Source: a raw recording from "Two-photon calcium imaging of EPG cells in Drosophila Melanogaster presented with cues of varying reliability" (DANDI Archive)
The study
The authors image the head-direction (EPG) cells of head-fixed Drosophila walking on an air-supported ball, with a bright stripe and/or wind as direction cues, to ask how cue reliability shapes the head-direction signal and how cues are combined and learned.

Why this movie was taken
One of many recordings across flies and cue blocks; this block is labelled bright stripe alone, in closed loop (the stripe moves with the fly's turns). Adult female, fly 35, 60D05/GCaMP7f; brighter means more calcium, a proxy for activity. The protocerebral bridge, a row of glomeruli in which each half maps all directions, runs across the frame. Top: fluorescence, mean of 12 planes. Bottom: rise above each pixel's 20th percentile, more smoothed; leftover brain movement also shows. 183 frames, 0 to 59.48 s, about 0.33 s apart (3 volumes averaged). Motion corrected in-plane; bleaching uncorrected; scale not recorded; view may be mirrored. Chosen for most turning among three random stretches. Ball heading (cumulative degrees): 0 at 0 s, about 6 and steady 9-13.5 s, -269 at 27 s, about -205 at 30-33 s, about -297 at 36-39 s, -377 at 46.5 s, -611 at 49.5 s, -723 at 58.5 s.

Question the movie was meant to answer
Where along the bridge is EPG activity at each moment, and how, if at all, does it relate to the fly's turning?

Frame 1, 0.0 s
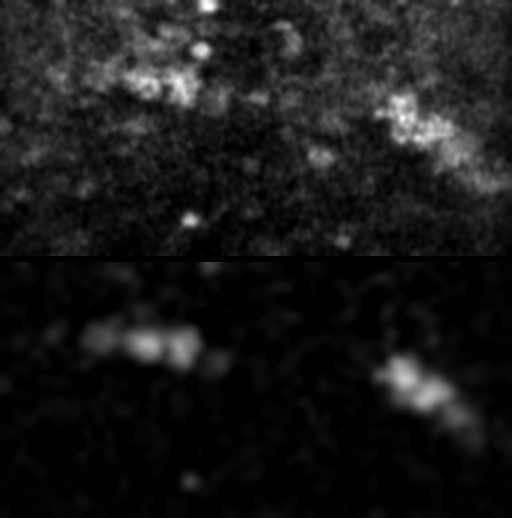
The EPG neurons, the fly's head-direction cells, are holding one heading estimate, written twice along the protocerebral bridge. Each EPG cell receives input in a wedge of the ellipsoid body and sends its axon to a bridge glomerulus, so one activity bump in the ring appears as a matching bump in each bridge half. Here GCaMP7f calcium is high in about two neighbouring glomeruli near the middle of each half, with weaker flanking glomeruli, while the medial bridge between the bumps is nearly quiet.

In other work, recurrent excitation with broad inhibition, partly through Delta7 cells in the bridge, keeps such a bump compact; P-EN neurons shift it when the fly turns, and visual ring neurons anchor it to cues such as the stripe. Since the stripe moves with the fly's turns, self-motion and vision should agree, and both bumps should travel in the same direction along the bridge, wrapping at its ends. The offset between bump and heading is arbitrary, so position alone does not reveal where the fly faces.

The ball heading starts at zero, and one frame cannot show tracking. The test is whether both bumps hold during the steady spell and move with later turns. Isolated spots away from the glomerular row are probably not part of this code.

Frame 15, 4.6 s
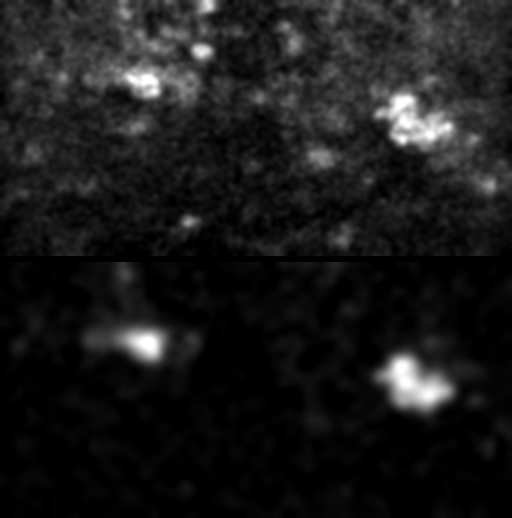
The EPG network sharpens its heading estimate, then follows a small turn out and back. By 1.6 s most weak flanking glomeruli have dimmed while calcium rises in the core of each bump, and the peaks end brighter than at the start. Recurrent excitation and broad inhibition probably strengthened the winning cells; in other work, bump strength also rises with rotational speed (PMC9729112), and this fly is turning.

The two halves shift together. At 1.6 s activity favours the lateral glomerulus of the active pair in one half and the medial one in the other. By 2.6 s it has tipped the opposite way in both, and between 3.6 and 4.6 s it swings back. These are the same direction along the bridge, as expected for one ring bump written twice, and each shift is less than a glomerulus.

The ball turns with the later part of this: heading goes from -26 degrees at 1.5 s to -62 at 3 s and back to -34 at 4.5 s. So the wobble is probably an updated estimate, driven by P-EN cells and the moving stripe, rather than drift. The first 1.5 s do not fit, since the bump tips the other way while heading falls by 26 degrees, so the offset was not fixed from the outset.

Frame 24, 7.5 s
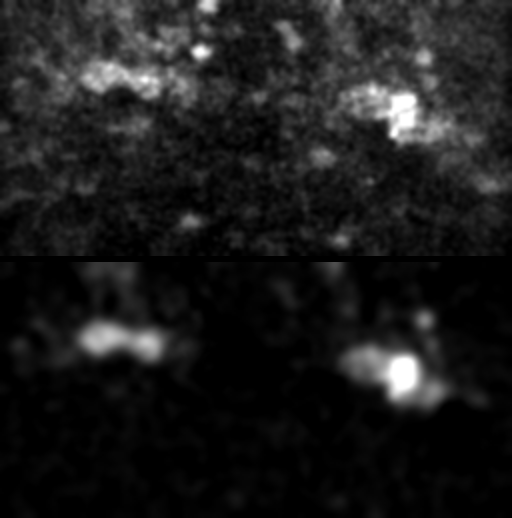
The EPG bump is moving along the bridge in both halves together, further than its earlier wobble, as the fly turns in the positive direction. A small shift at 5.2-5.6 s largely reverses by 5.9-6.5 s. From 7.2 s activity moves the same way again: in one half calcium passes from the medial glomerulus of the active pair to the lateral one until they are about equal, and in the other the lateral glomerulus dims while a new, more medial one lights up by 7.5 s. Lateral in one half and medial in the other is a single direction along the bridge, supporting one ring bump written twice.

Each bump is now broader, and one half's peak is dimmer, as expected if new cells are recruited while calcium in the old ones still decays.

The shift is somewhat under a glomerulus, which is about 45 degrees of ring (PMC5440168). The ball heading matches it in time and size: it slips from -34 to -43 degrees between 4.5 and 6 s, then rises to 4 by 7.5 s. This is the reverse of the bump's direction during the negative turn near 3 s, so the estimate is probably being updated by P-EN input and the stripe rather than drifting.

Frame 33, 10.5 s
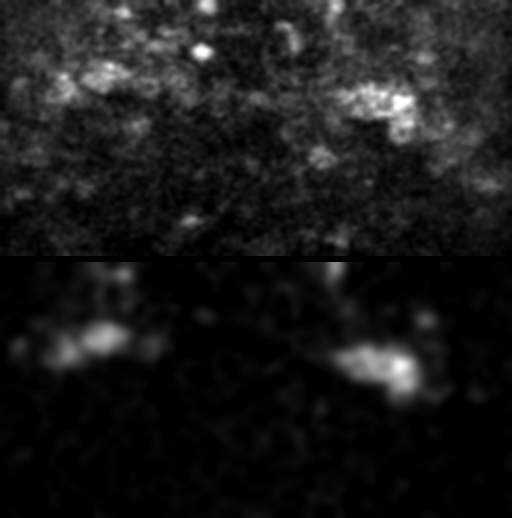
The EPG bump finishes its slide in the positive-turn direction and then settles as the ball becomes still. In one half, a new glomerulus lateral to the active pair gains calcium from 7.8 s and is clear by 8.2-9.5 s, while the medial member fades to a faint remnant by 10.5 s. In the other half, the bright lateral core and its lateral flank dim while the medial neighbour holds, ending closer to the core. One ring bump is therefore moving, still in register across both halves, as a gradual handover mostly complete by 9.5 s.

The ball has already reached 4 degrees at 7.5 s and stays near 6 from 9 s, so the last half-glomerulus of travel follows the turn. Slow calcium decay or a lagging estimate could explain that, with some drift. Counted from 4.6 s, when heading was about -34 degrees, the bump has moved a little over a glomerulus for a turn of about 40 degrees, so it has tracked that turn closely. It does sit more than a glomerulus from its 0 s position at nearly the same heading, an offset change that dates from the first seconds.

Peak calcium also falls, perhaps because the fly has stopped turning; in other work, bump strength rises with rotational speed (PMC9729112).

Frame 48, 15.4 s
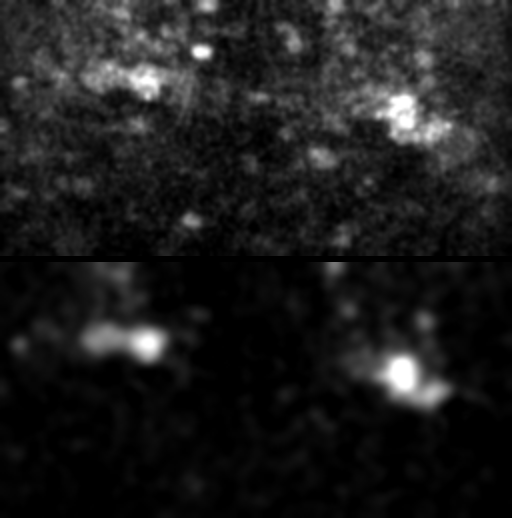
The EPG network holds a broad, dim bump while the fly's heading is steady, then sharpens it and moves it back the other way as a negative turn begins. From 10.5 to 13.1 s the same glomeruli stay active in both halves with only flank flicker, which fits the steady ball. By 13.7 s calcium in the lateral flank of one half has fallen. The medial neighbour there then rises to nearly match the core by 14.4 s and exceeds it from 15.0 s. In the other half the medial part fades as the core brightens and a lateral neighbour joins. This again is a single direction along the bridge, opposite to the earlier slide.

The brightening and narrowing suggest renewed drive, probably from walking and turning. The shift starts as the steady spell ends: heading leaves 6 degrees after 13.5 s and is -18 at 15 s. P-EN-driven updating during a turn, with the stripe moving in agreement, therefore explains it better than a correction of drift. The bump nears its 4.6 s glomeruli as heading nears the -34 degrees it had then, so the offset has held over these 10 s.

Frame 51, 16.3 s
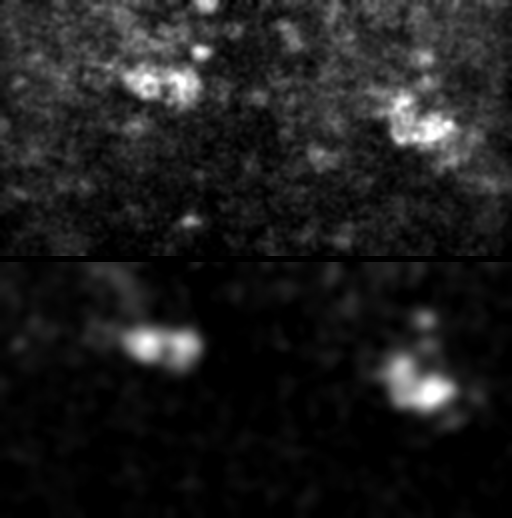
The EPG bump keeps travelling in the same direction as at 15.4 s, and its last step is fast. Until 16.0 s the change is gradual: in one half the lateral flank fades behind the bright core, while in the other the lateral neighbour gains calcium. Within the next third of a second, a more medial glomerulus in the first half lights up almost to the level of the core, and in the other half the lateral neighbour overtakes the former core. Both halves thus step together by roughly half a glomerulus.

This accompanies a real turn: heading goes from -18 degrees at 15 s to -68 at 16.5 s, probably with P-EN input pushing the bump and the stripe moving in agreement. The newly active medial glomerulus was almost silent at 4.6 s but active at 2.6-3.6 s, when heading passed about -62 degrees. The same heading has thus called up the same pair of glomeruli twice, which argues that the offset is holding and that the bump is neither overshooting nor simply undoing drift. The old core's persisting brightness may partly be slow calcium decay.

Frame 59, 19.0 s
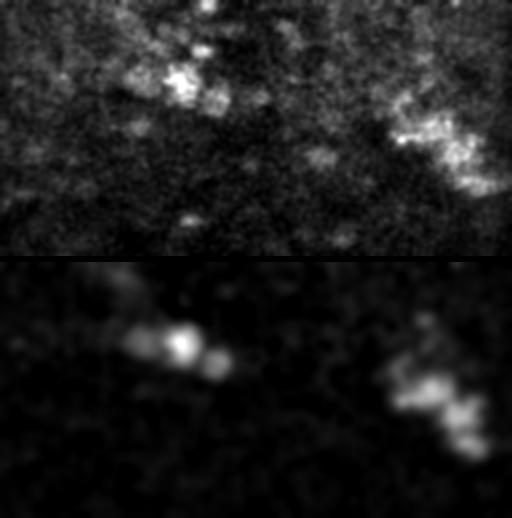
The EPG bump travels further in the same direction, in two advances separated by a hold that matches a pause in turning. By 16.7 s the medial glomerulus of the active pair in one half has overtaken its lateral partner. Through 17.6 s that partner dims, while in the other half the medial part weakens and a more lateral glomerulus gains calcium. At 18.0-18.6 s the trailing glomeruli partly recover in both halves, so the advance stalls or slips back slightly. By 19.0 s a new medial glomerulus lights up in the first half, and in the other, activity spreads strongly into two lateral territories.

The ball shows the same two stages: heading is -68 degrees at 16.5 s and -70 at 18 s, then -158 by 19.5 s. The small movements within the pause are probably noise in the estimate, while the renewed advance is probably P-EN-driven updating helped by the moving stripe. The second half's broad, dimmer bump at 19.0 s probably mixes newly recruited cells with lingering calcium in the old ones.

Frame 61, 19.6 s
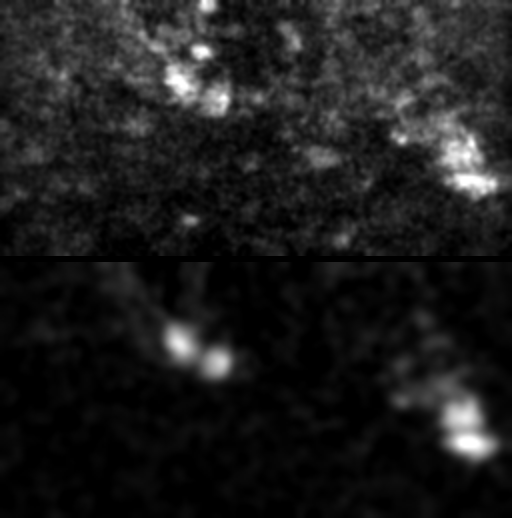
The EPG bump completes the step begun at 19.0 s and settles onto new glomeruli, becoming narrower and brighter. Most of the handover takes a third of a second. By 19.3 s one half has lost its lateral flank while the new medial glomerulus gains calcium. In the other half the medial territory fades sharply as the two lateral ones brighten, the outermost becoming the peak. From 19.3 to 19.6 s the trailing activity fades a little more and the first half's pair nears equality, so the step is slowing.

The rapid loss of trailing calcium supports the idea that the broad bump at 19.0 s was a transition. Inhibition, probably partly through Delta7 cells, is likely silencing the old EPG cells while P-EN input recruits the new ones. Heading drops 88 degrees between 18 and 19.5 s, so this is a turning bout. The bump covers only about 55 degrees of ring in that time, so it is starting to fall behind the turn.

The second half's bump is now near the bridge's lateral end, or the imaged edge; further travel should make it reappear medially in that half.

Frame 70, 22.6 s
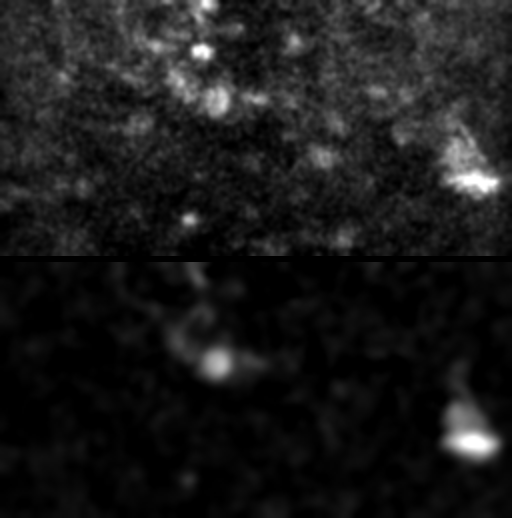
The EPG network holds its new heading estimate for over a second, then moves the bump on by about half a glomerulus in the same direction. From 19.6 to 20.9 s both halves keep the same active pair while the trailing medial remnant in one half fades, as expected of old cells losing calcium under inhibition. The handover starts around 21.6 s: by 22.2-22.6 s the lateral glomerulus of the pair in the other half is only a faint remnant, its medial partner carries the peak, and a weak signal appears further medially. Across the bridge, the outermost glomerulus dominates as its inner neighbour dims.

The matched shift supports one ring bump, and its size fits the ball: heading moves only from -158 degrees at 19.5 s to -169 at 21 s and -188 at 22.5 s, about 30 degrees in all. P-EN input and the moving stripe probably drive this slower update together.

The outermost bump has not clearly reappeared medially in its half, so the predicted wrap remains untested.

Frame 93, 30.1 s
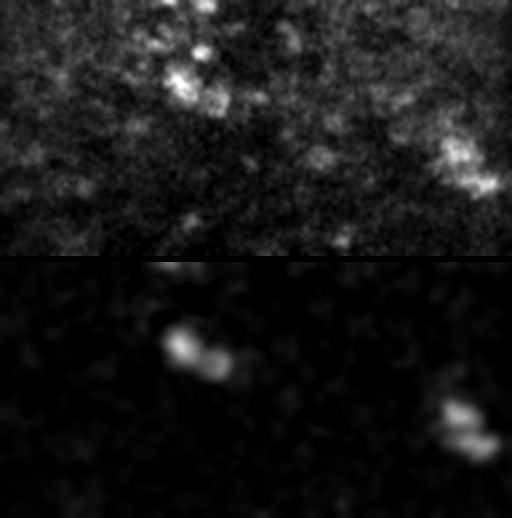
The EPG bump reaches its furthest advance near 27.5 s, then reverses within a second as the ball heading reverses too. It slips back slightly at 23.5-24.2 s, when the trailing glomerulus brightens in both halves although heading is still creeping negative, so this is probably noise or drift. By 25.2-26.1 s it has moved on again: in one half activity spreads into the next medial glomerulus, while in the other the outermost dominates. At 27.5 s the trailing partners are almost silent. They light up again from 28.1 s, and by 30.1 s they lead in both halves as the front dims.

Heading goes from -188 degrees at 22.5 s to -269 at 27 s, then back to -210 by 28.5 s and -203 at 30 s, so opposite turns again move the bump opposite ways. P-EN input and the moving stripe probably both push it back. The gain is low, however: the return is about 35 degrees of ring for 66 degrees of turning, and the whole advance since 13.5 s is about four glomeruli for 275 degrees. The estimate is therefore lagging the fly by more than a glomerulus or two, and no clear medial wrap has appeared.

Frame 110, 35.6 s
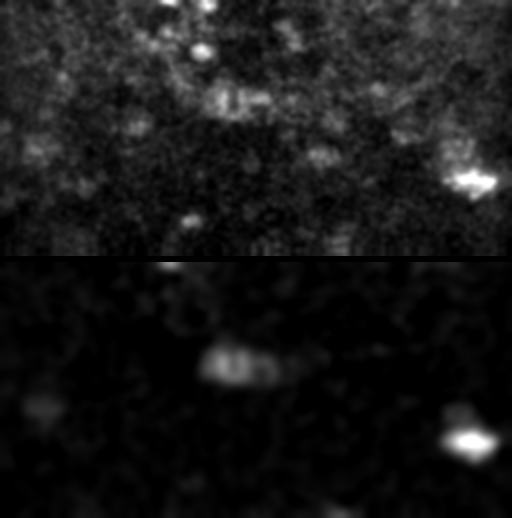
The EPG bump wobbles while the ball heading is steady, then advances quickly when the fly turns. From 30.1 to 32.7 s heading stays near -205 degrees, yet the peak passes to the medial partner in one half and the lateral in the other. It partly tips back at 33.7 s, all within the same glomeruli, so this is a small shift of roughly a quarter of a glomerulus, probably noise or drift.

Between 35.0 and 35.6 s the trailing glomerulus in the first half falls silent as calcium spreads medially. Across the bridge, the outermost glomerulus brightens and its inner neighbour fades to a remnant. This matches the direction of the earlier negative rotation, and heading drops from -216 degrees at 34.5 s to -295 at 36 s. The bump moves a little less than a glomerulus for nearly 80 degrees of turning. Opposite turns move the bump opposite ways, strengthening the case for tracking, with P-EN input and the stripe probably acting together.

A weak signal also appears at the first half's lateral end within the same step. Brain movement does not obviously jump here, so it is probably the start of a wrap.

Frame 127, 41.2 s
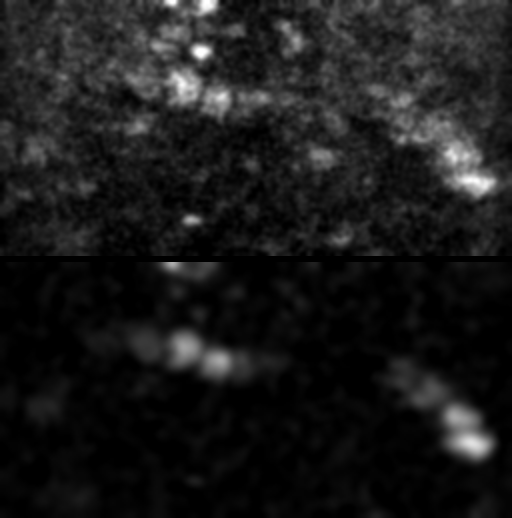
The EPG network holds its advanced heading estimate while the fly's heading is steady, then the bump reverses. From 36.6 to 38.6 s, the same medial group in one half and the outermost glomerulus in the other stay active, with the trailing partners almost silent, matching the steady ball at about -297 degrees. The outermost bump's inner neighbour returns faintly at 38.9-39.2 s and clearly at 40.2 s, as a lateral glomerulus lights up in the first half. By 41.2 s that glomerulus equals its medial partner, while across the bridge the inner neighbour reaches about three quarters of the outermost and two more medial territories glow.

This is the positive-turn direction. Heading swings from -332 degrees at 40.5 s to -248 at 42 s, so the widest part of the reversal fits a real positive turn, relayed by P-EN cells and the stripe. Its beginning does not fit: the bump starts back while heading goes from -297 to -332 between 39 and 40.5 s. Drift, or a quick turn hidden between the heading samples, could explain that. The broad bump at 41.2 s probably mixes new recruits with lingering calcium.

The first half's weak lateral-end signal persists through the hold and fades with the reversal, making a partial wrap likelier than brain movement.

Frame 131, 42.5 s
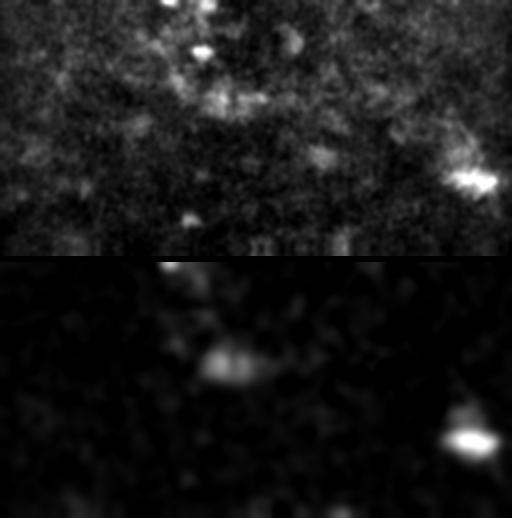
The EPG bump turns around again and returns toward its 36-39 s position, so the reversal at 39-41 s was a brief excursion. The tail goes first: by 41.8 s the two medial territories glowing in one half have fallen nearly silent, while the outermost glomerulus brightens. Its inner neighbour stays active until 42.2 s, then drops to a remnant by 42.5 s. Over the same period, the lateral glomerulus in the other half loses its share and nearly disappears, leaving calcium in a more medial pair. Both halves again shift in one direction along the bridge.

This is the direction seen with earlier negative turns. Heading peaks near -248 degrees at the 42 s sample and is back to -296 by 43.5 s, close to its 36-39 s value, and the bump goes back to nearly the same glomeruli. The excursion and return therefore look like a fast positive turn followed by a negative one, with P-EN input and the stripe probably acting together, rather than drift and correction.

The halves differ strongly in brightness. The outermost glomerulus is bright whenever it is active, so this probably reflects cell number, sensor expression or depth rather than unequal drive.

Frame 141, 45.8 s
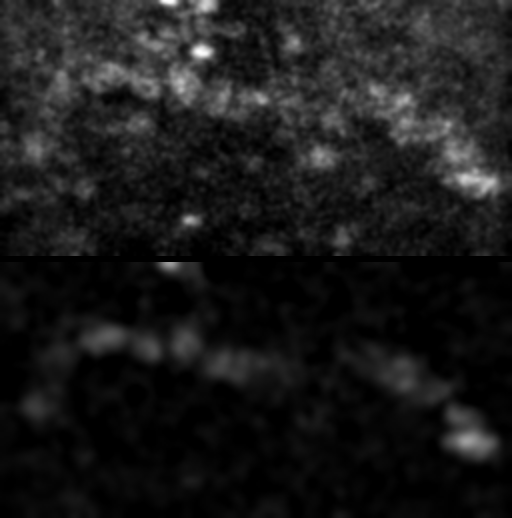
The EPG network holds its heading estimate for about 2.5 s, then the compact bump gives way to weak activity spread along most of both bridge halves. From 42.5 to 45.1 s the medial group in one half and the outermost glomerulus in the other stay dominant, with only partial returns of their trailing neighbours. By 45.8 s both peaks have dimmed sharply, while calcium rises in a chain of glomeruli reaching the first half's lateral end and in middle and medial territories across the bridge.

The hold is not a still fly: heading moves from -248 degrees at 42 s to -296 at 43.5 s and -319 at 45 s, so the estimate is again falling behind. Because every other location gains activity while the old peaks lose it, inhibition has probably stopped favouring a single winner. The stripe, now well away from where the bump would place it, may be recruiting cells elsewhere. The turn itself is under way, with heading reaching -377 by 46.5 s, but that average of about 40 degrees per second is too slow to smear a bump along the whole bridge unless it came in a burst. Direction is unreadable here; where the bump re-forms should help.

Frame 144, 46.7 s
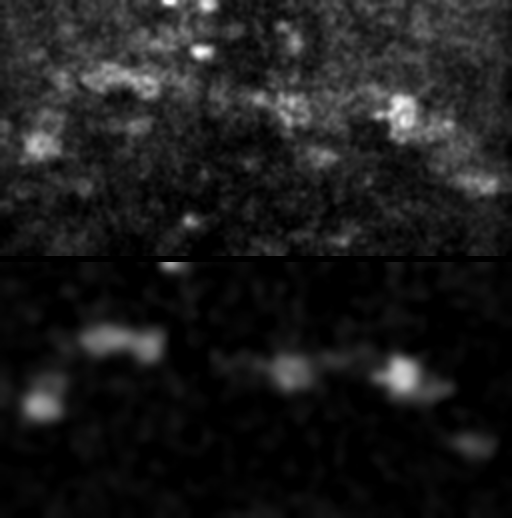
The EPG network partly recovers its old heading estimate, then abandons it for a new one within about a third of a second. At 46.1-46.4 s the outermost glomerulus of one half is again the brightest site; the medial group across the bridge leads its half at 46.1 s, but by 46.4 s the lateral end has drawn level with it. The collapse at 45.8 s was therefore only partial, not a full loss of the winner.

By 46.7 s those old sites are faint, and calcium peaks in a mid-half glomerulus on one side and a pair of lateral-to-middle glomeruli on the other. A second active site also appears in each half: near the midline in the former, at the lateral end in the latter.

These second sites lie just past the bridge's ends, on the path of a bump that wrapped and kept going, and the lateral-end one has been rising since 45.1 s. A backward shift would be shorter, but some of the glomeruli it would cross have just fallen silent. Heading falls 58 degrees between 45 and 46.5 s and 73 more by 48 s, so a negative turn driving P-EN input is plausible. The jump, about five glomeruli if forward, far exceeds that turning rate. It may be the stripe pulling a lagging estimate to a new place, with two estimates briefly competing.

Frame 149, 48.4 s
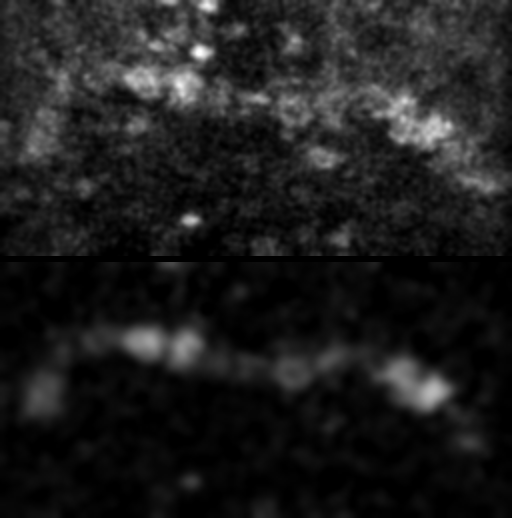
The EPG bump keeps travelling in the direction of earlier negative turns, which supports last note's wrap past the bridge's ends over a backward shift. From 46.7 to 47.1 s one half concentrates its calcium in the more medial glomerulus of its pair. That glomerulus stays on top until 48.0 s, and by 48.4 s a still more medial neighbour has almost matched it. Across the bridge the mid-half glomerulus is joined by its lateral neighbour, which leads by 48.4 s. The travel is a little under a glomerulus, and heading falls 73 degrees between 46.5 and 48 s, so the estimate is moving with the turn at a reduced rate, with P-EN input probably pushing it.

The second sites are not just lingering calcium. The near-midline one brightens until 47.4 s, then dims and spreads laterally, in the same direction as the main bump; the lateral-end one peaks at about 47.1 s and fades gradually. A weaker competing estimate, incompletely suppressed by inhibition, is plausible. The dimmer, broader activity at 48.4 s suggests another handover.

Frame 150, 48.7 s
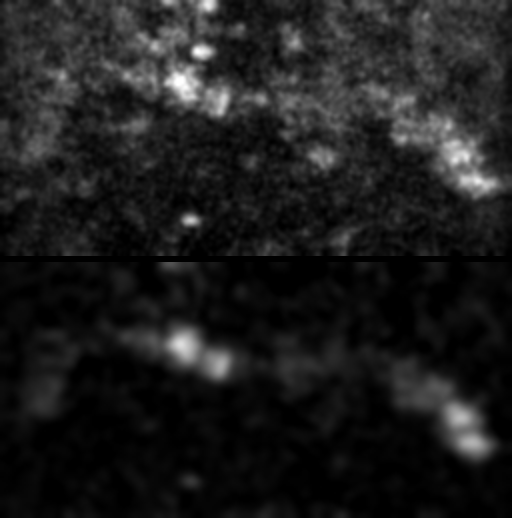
The EPG bump makes the handover that the broad activity at 48.4 s suggested, jumping on in the same direction and becoming compact again within a third of a second. In one half calcium drains from the lateral glomerulus of the pair, its medial partner takes the peak, and a still more medial glomerulus lights up. Across the bridge the mid-half pair fades to a dim tail as the two outermost glomeruli brighten to near equality. This is a step of about one glomerulus, perhaps more, within the 234-degree negative turn, so strong P-EN drive is likely. The tail probably mixes calcium decay with frame averaging.

The second sites near the midline and at the opposite lateral end dim together, so inhibition is probably suppressing the competing activity as one bump wins.

The outermost pair was also active around 30 s, at about -205 degrees. One lap later would be -565, within the range crossed between 46.5 and 49.5 s. The bump may therefore have nearly completed a lap with a similar offset, though exact heading here is not given.

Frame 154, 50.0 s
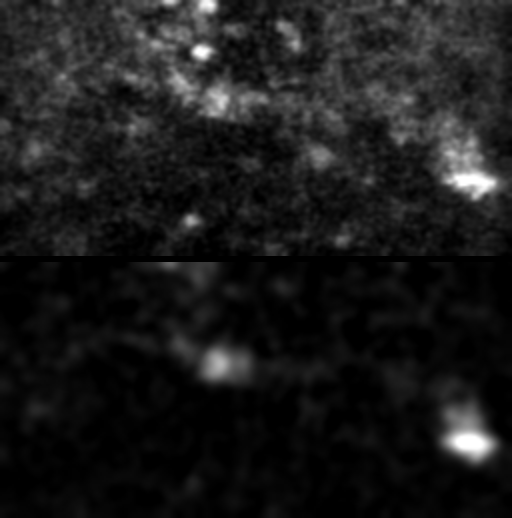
The EPG bump keeps advancing in the same direction, now as a smooth handover within the glomeruli it jumped to at 48.7 s. In one half the lateral glomerulus of the pair leads until 49.0 s, is overtaken by its medial partner at 49.3 s and is a faint remnant by 50.0 s, as a still more medial neighbour gains weak calcium. Across the bridge the outermost glomerulus takes the lead at 49.3 s and its inner neighbour then dims.

The trailing tail and the competing second sites also fade to near background, so inhibition has probably settled on one winner.

Heading is -611 degrees at 49.5 s, equivalent to -251 one lap earlier. The pattern falls between those seen near -205 and -269 degrees, which strengthens the case for a completed lap with a similar offset. The offset was not constant throughout, since the bump still sat at its -297 degree site near 46.4 s, when heading was about -377. P-EN input and the stripe could both have restored it.

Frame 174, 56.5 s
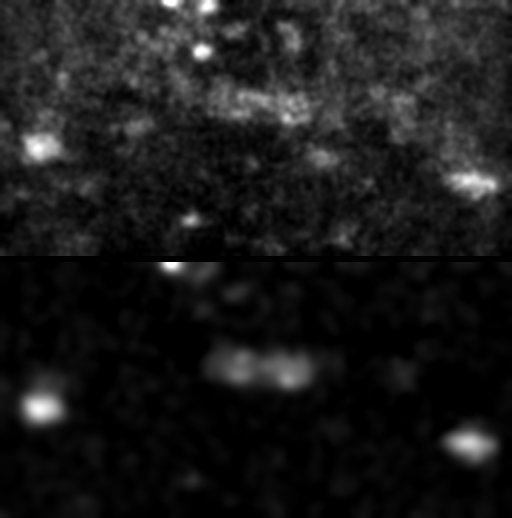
The EPG bump keeps its place for about 6 s apart from one brief slip, then wraps around the ends of both bridge halves in about a third of a second. The medial pair in one half and the outermost glomerulus in the other stay active to 55.9 s. At 51.3-52.0 s the trailing glomerulus brightens again in both halves, so the bump slips back by about half a glomerulus, then returns by 52.6 s. The trailing flanks are nearly silent by 53.3 s, and by 55.6 s the outermost glomerulus's inner neighbour is partly back. Heading is -605 degrees at 51 s, -652 at 52.5 s and -656 at 55.5 s, so the hold fits slow turning and the return fits a negative turn.

Between 56.2 and 56.5 s the nearly silent lateral-end glomerulus of the first half becomes bright while the lateral member of its medial pair weakens, and across the bridge a glomerulus beside the midline lights up as the outermost dims. Opposite ends of each half serve neighbouring ring wedges, so this is one short step in the negative-turn direction, and the clearest wrap so far. The old sites stay active, probably because the bump spans the seam, with some calcium decay.

Heading falls 40 degrees, from -656 at 55.5 s to -696 at 57 s, about one glomerulus, so P-EN input and stripe motion during a turn are likely drivers.

